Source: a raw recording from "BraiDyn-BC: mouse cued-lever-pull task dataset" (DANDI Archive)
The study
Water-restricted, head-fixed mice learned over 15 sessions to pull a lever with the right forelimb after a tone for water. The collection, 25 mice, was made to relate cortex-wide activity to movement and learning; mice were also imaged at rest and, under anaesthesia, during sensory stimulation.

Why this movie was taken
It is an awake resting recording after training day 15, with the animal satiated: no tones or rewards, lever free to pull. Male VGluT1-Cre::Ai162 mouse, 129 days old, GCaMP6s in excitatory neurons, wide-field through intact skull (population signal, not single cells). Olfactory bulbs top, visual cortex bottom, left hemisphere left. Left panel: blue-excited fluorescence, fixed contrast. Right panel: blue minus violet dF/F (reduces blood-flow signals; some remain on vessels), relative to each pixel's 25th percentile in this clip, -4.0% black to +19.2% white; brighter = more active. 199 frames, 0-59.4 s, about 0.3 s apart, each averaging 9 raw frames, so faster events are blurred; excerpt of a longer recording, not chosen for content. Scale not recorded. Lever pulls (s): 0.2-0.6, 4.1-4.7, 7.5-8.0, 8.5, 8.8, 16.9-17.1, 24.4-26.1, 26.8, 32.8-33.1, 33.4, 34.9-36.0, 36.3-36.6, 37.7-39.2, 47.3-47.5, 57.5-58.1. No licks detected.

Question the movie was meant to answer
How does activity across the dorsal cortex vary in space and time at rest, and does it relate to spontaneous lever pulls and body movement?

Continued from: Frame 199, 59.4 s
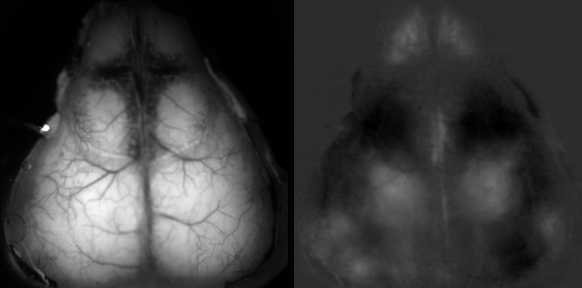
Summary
Thalamic input, links between areas, callosal fibres and arousal signals drive excitatory neurons, whose pooled calcium GCaMP6s reports. In this awake, unrewarded mouse, dorsal cortex moved among several mostly bilateral patterns. At 0.0 s the bulbs and parietal cortex were already active. Around many pulls or bouts (4.1, 7.5-8.8, 24.4-26.1, 34.9-39.2, 57.5 s), limb and trunk somatosensory cortex activated on both sides, often joined by posterior barrel cortex, and sometimes outlasted the pull, although blood-flow correction enlarges these tails.

As longer bouts ended, anterolateral sensory or lateral frontal cortex fell below baseline while posterior or limb areas persisted (28.2, 40.5, 59.4 s). Between pulls, usually with little body movement, lateral frontal phases (10.8, 15.9, 30.6, 45.3, 53.7 s) and visual activations (15.0, 45.9, 54.6-57.0 s) arose, with somatosensory troughs at 23.7, 46.5 and 54.0-56.4 s. The bulbs rose and fell with body movement, probably through sniffing. Baseline is each pixel's 25th percentile, so "below baseline" does not mean silent. At several pull onsets the sagittal sinus brightened far more than the tiny image shifts could explain, so venous blood probably left it; in other mice locomotion onset lowers haemoglobin in large draining veins (PMC11931294).

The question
Largely answered for this minute. Resting activity varied strongly by region and within a second or less: left and right usually matched, but front and back, or limb and visual areas, often diverged (28.2, 54.0, 59.4 s). Over 2 s blocks, load-sensor body movement tracked the bulbs, limb/trunk and medial frontal cortex (r about 0.8) and visual cortex less (0.6), but not lateral frontal cortex (-0.15). A second resting mouse gave the same strong bulb and limb/trunk relation and the same lateral frontal exception; a mouse with steady movement and no pulls showed no clear relation. Limb and trunk cortex rose within a frame of all nine pull onsets that followed at least 1 s without pulling, least at 34.9 s, but the 26.8 s pull inside a bout brought no new rise. Pulls and body movement rose together (r 0.8), so their effects cannot be separated here; in pull-free blocks only the bulbs kept a clear link to movement (r 0.6). Large changes also came with little movement (43.5-46.5, 54.0-57.0 s), so some activity is internal or follows unmeasured eye and face movements. One minute cannot establish cause.

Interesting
1. Lateral frontal cortex stands apart: alone among the large regions it did not follow body movement, here or in a second mouse, and it was often high when limb/trunk cortex was low (54.0 s) and low when limb cortex was high (59.4 s). This could reflect competing orofacial and limb or postural networks. The exception is clear, its meaning uncertain, since both also rise together (57.9 s). Test by correlating the areas over whole sessions with face and body video, then silencing one area.

2. Right limb/trunk cortex developed a small one-sided low from about 20 s, clearest at 21.6 s, yet was the strongest cortical focus by 24.9 s. At 21.6 s most of it came from the violet reference rather than from lost calcium fluorescence, so a local blood change probably contributes; by 23.7 s calcium fluorescence had fallen on both sides. Test with local electrode recordings, interneuron imaging and reflectance measurements of blood flow.

3. Visual cortex and a midline strip burst together three times about 1.2 s apart (54.6, 55.8, 57.0 s) without pulls and, at first, with almost no body movement. Eye movements, arousal or internal drive could pace them. The coupling is moderately convincing, the rhythm weakly so. Test with pupil and eye tracking, complete darkness, and longer recordings at full frame rate.

